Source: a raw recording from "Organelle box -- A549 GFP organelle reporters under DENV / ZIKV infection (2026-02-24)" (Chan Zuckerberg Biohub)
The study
Live A549 human lung adenocarcinoma cells, each well carrying one GFP-tagged organelle marker, were imaged in 3D on a spinning-disk confocal every 6 hours under four conditions: two uninfected replicate wells, one with Dengue virus and one with Zika virus. The archive says only that filming began a few hours after virus was added to the infected wells, and gives no dose.

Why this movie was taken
It is one uninfected field (well A6) of the PEX3 set, a control for comparison with the infected wells. It was not chosen for any event. Left panel: GFP-tagged PEX3, a peroxisome marker, as a maximum projection that may not span the cells' whole depth (gamma 0.7, fixed contrast; the brightest parts can saturate). Right panel: label-free phase of the same field, one plane, reconstructed from brightfield. Scale 0.352 µm per pixel. Only 4 frames, at 0, 6, 12 and 18 h after the first, so cells can move, divide or detach unseen between them. Bleaching, drift and focus are not corrected. No channel reports infection.

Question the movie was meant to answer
Without virus, how do the PEX3 signal and the cells look over 18 h, and what, if anything, changes between frames?

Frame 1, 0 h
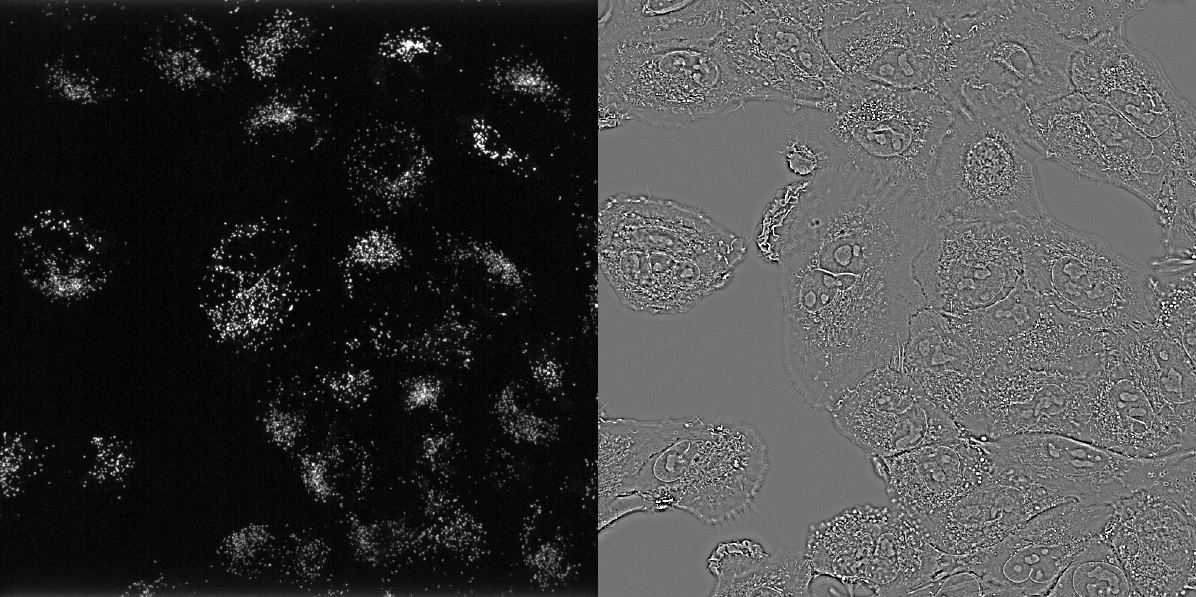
These A549 cells, an epithelial line from a lung adenocarcinoma, carry GFP on PEX3, a peroxisomal membrane protein that receives PEX19 and its cargo so that new membrane proteins can be inserted. Peroxisomes oxidise very-long-chain fatty acids, help make ether lipids and handle hydrogen peroxide. They also host MAVS antiviral signalling. In other work flavivirus capsid proteins bound PEX19 and peroxisome numbers fell, though later work on Zika capsid found the loss largely independent of that binding (PMC8874546). This uninfected field shows how much the organelles vary without virus.

At the start the cells are spread and adherent, in patches with open substrate between them, and phase shows nuclei with nucleoli in most. PEX3 sits in many separate puncta with little diffuse signal, as expected if the tagged protein is in peroxisomal membranes. The peroxisomes gather around or to one side of the nucleus, probably along microtubules near the centrosome. The large central cell appears binucleate, with a row of peroxisomes along the cleft between its nuclei but most of them already to one side, beneath the nuclei. To its right, one cell has a round, coarsely granular centre without nucleoli and dim peroxisomes scattered around it, perhaps early mitosis. Brightness differs among neighbours, perhaps through expression, cell thickness or projection depth. A few shrunken bodies beside spread cells show almost no PEX3, so they are probably cell remains or dying cells.

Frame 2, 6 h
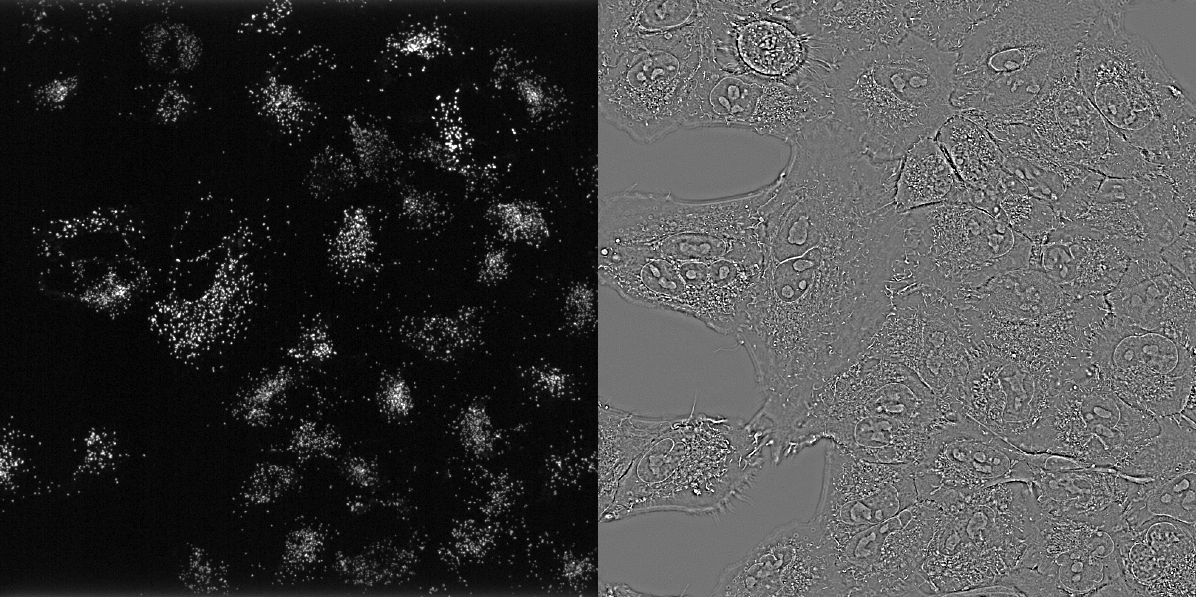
The uninfected cells keep moving and probably dividing, while PEX3 stays in discrete puncta with no obvious loss of peroxisomes. Near the top left, one cell has rounded up with retraction fibres radiating to the substrate, as in mitosis. Its dim puncta spread through the cytoplasm around a darker centre, fitting peroxisomes excluded from the chromosomes and spindle, though the chromosomes are unlabelled. Right of the central cell, two small, sharply bordered neighbours with similarly faint puncta lie where the cell with the granular centre was at 0 h. They are probably its daughters, each inheriting peroxisomes, although one shows about three times the PEX3 signal of the other; the division itself fell between frames.

Cells have also migrated into open substrate: the island at the left now touches the central cell, and the gap at the upper right has closed. The island is probably two overlapping cells. Three nuclei in a row carry a compact peroxisome cluster beneath them, while an elongated fourth nucleus carries a separate arc of brighter peroxisomes above it. The central cell still has two nuclei, and its peroxisomes, already mostly on one side, have moved further from them, probably carried along microtubules as it changed shape. The shrunken bodies are gone, probably detached.

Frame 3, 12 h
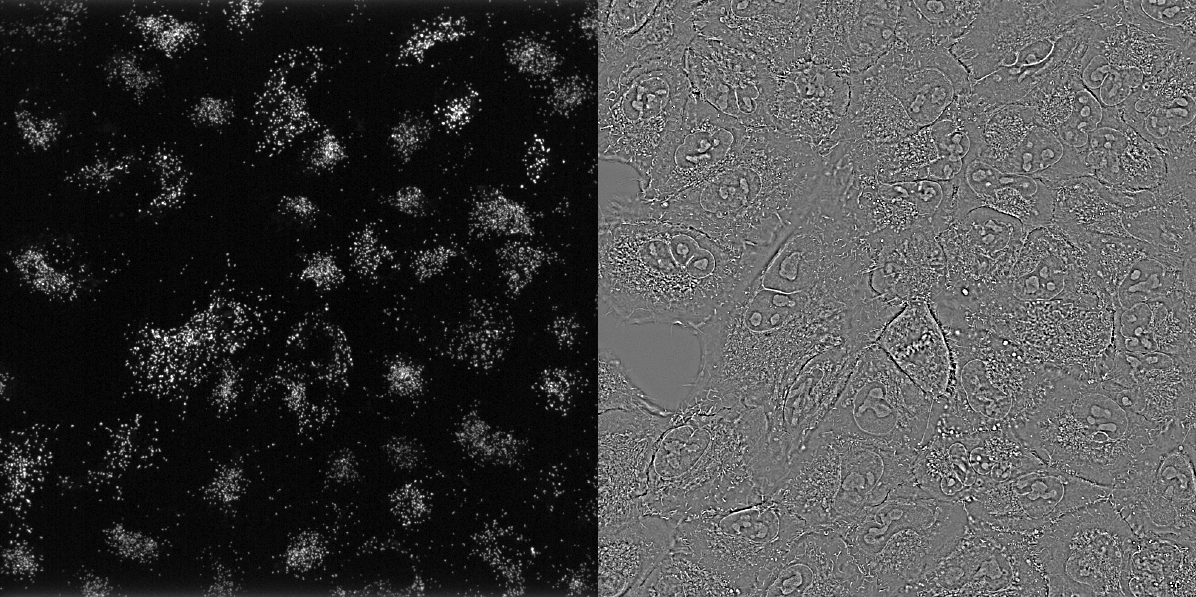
The uninfected cells are closing into a near-continuous sheet while keeping abundant, separate peroxisomes. Only about 2% of the field is still bare, against about 11% at 6 h, probably through migration, spreading and division, and PEX3 puncta have risen with the cells rather than thinned.

The rounded cell seen at 6 h is gone. Flat cells with compact PEX3 clusters occupy its area, so it probably divided and respread, but the daughters cannot be assigned. Below and right of the binucleate cell, a thick, sharply bordered cell now has a granular bar across its middle. Its peroxisomes form a loose ring around a darker centre, suggesting metaphase, with peroxisomes kept out of the spindle and chromosomes even though the cell is not fully round. They do not form the two tight spindle-pole clusters described in HEK293 cells (PMC2633614).

The binucleate cell keeps both nuclei, and nearly all its peroxisomes now lie beneath and to one side, further from the nuclei than before. At the left, the trinucleate cell keeps a compact cluster, now beside and below its nuclei. The fourth nucleus and its arc of peroxisomes are no longer above it. That second cell has probably crawled into the upper-left gap, where a flat cell carries a similar crescent, though it was not followed.

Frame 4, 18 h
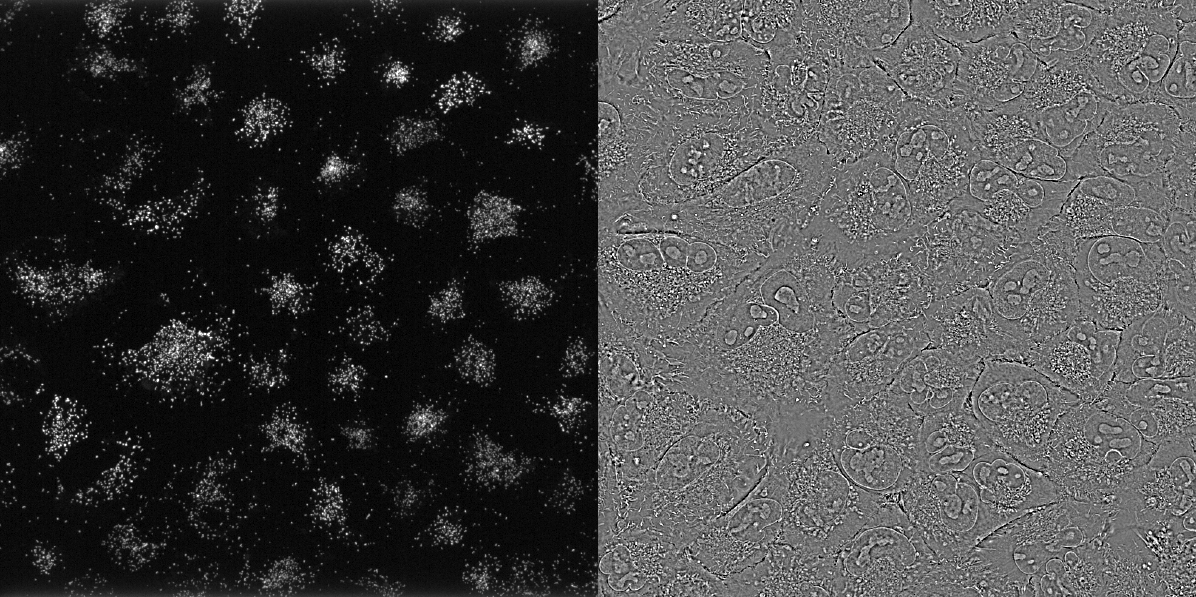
The uninfected cells have now closed the last large gap, at the left edge, into a nearly complete sheet, and their peroxisomes remain abundant, separate puncta. Many cells hold a cluster beside the nucleus, but the typical cluster covers about as much area as at 0 h (roughly 80 to 90 µm²), so crowding has not visibly compacted the organelles across the sheet. Microtubules probably keep them near the centrosome at either density.

The suspected metaphase cell is gone. Several flat cells with nucleoli and similarly sparse puncta lie in and around its area, so it has probably divided and respread, but neighbours have shifted and its daughters cannot be picked out. No cell is clearly in mitosis in this frame.

The binucleate cell has condensed its peroxisomes into a denser cluster below its nuclei, closer to them than at 12 h. Nearly all of them were already on that side, so the cluster tightened without becoming more one-sided. Its left neighbour still shows three nuclei in a row, with peroxisomes now banded beneath all of them.

Over 18 h, then, the uninfected cells rearrange and redistribute peroxisomes without loss: about 41 puncta per 1,000 µm² of cell-covered area at 0 h and 45 at 18 h. Position or clustering alone would therefore be weak evidence of infection.

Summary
Peroxisomes are dynamic organelles that carry out lipid and peroxide metabolism. PEX3 helps insert their membrane proteins, so its puncta mark peroxisomes, while probably microtubules set their position; in mammalian cells kinesin and dynein move them (PMC5888202). At 0 h these uninfected A549 cells lay in patches, with peroxisomes around or beside their nuclei and one cell perhaps entering mitosis. By 6 h they had moved into open substrate, two small neighbours lay where that cell had been, and another cell had rounded up, probably for mitosis, with dim dispersed puncta. By 12 h the sheet was nearly continuous, and a thick cell with a central granular bar and a loose peroxisome ring suggested metaphase. By 18 h that cell was gone, with no assignable daughters, and the last large gap had closed. The large binucleate cell kept both nuclei. About four fifths of its PEX3 signal lay beneath them at 0 h and nearly all at 12 and 18 h, condensing between those two frames. Peroxisomes stayed abundant and separate, although no division was seen directly.

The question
This movie answers the question partly. Without virus, PEX3 remains punctate and abundant in all four frames, with no shift to diffuse signal. Resolved puncta number about 41, 45, 50 and 45 per 1,000 µm² of cell-covered area at 0, 6, 12 and 18 h, their typical brightness barely changes, and three other uninfected fields also show no decline. The cells grow more crowded, with bare substrate falling from about 18% to none, but the typical perinuclear cluster does not shrink. Position changes most in single cells: the binucleate cell shifts and then condenses its peroxisomes, a trinucleate neighbour moves its cluster around its nuclei while an overlapping cell apparently leaves, and the 6 and 12 h frames show probable mitotic cells with dispersed or ring-like peroxisomes. The movie cannot settle small changes in number, size or brightness, because dense clusters hide puncta, the projection may miss cell depth, and bleaching and focus are uncorrected. Fields of one well are not independent, so variation between wells stays open.

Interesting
1. The binucleate cell moves its peroxisomes to one side as its surroundings fill, then condenses them. Crowding may reposition the centrosomes that anchor microtubules, or the cell may simply change shape. Crowding alone is doubtful, since clusters elsewhere did not tighten. The shift is clear, the cause a guess. Imaging tubulin and centrosomes at several densities, with and without nocodazole, would test it.

2. The large multinucleate cells hold more resolved peroxisomes than their neighbours, roughly 150 or more in the binucleate cell and 50 to 95 in the trinucleate one, against about 35 to 45 in a typical cluster. The binucleate cell persists without visible division. Peroxisome number may scale with cell volume or ploidy, perhaps after failed cytokinesis. I am confident of the abundance, not of its origin. Three-dimensional counts against volume and DNA content would test scaling, and faster filming would reveal how such cells arise.

3. Some cells at the upper right have brighter, coarser puncta in every frame, though fewer stand out at 18 h and identities are uncertain. This could reflect inherited expression, larger peroxisomes or tight clusters. Confidence is low. Lineage tracking, with endogenous PEX3 or PMP70 staining and super-resolution imaging, could separate these.

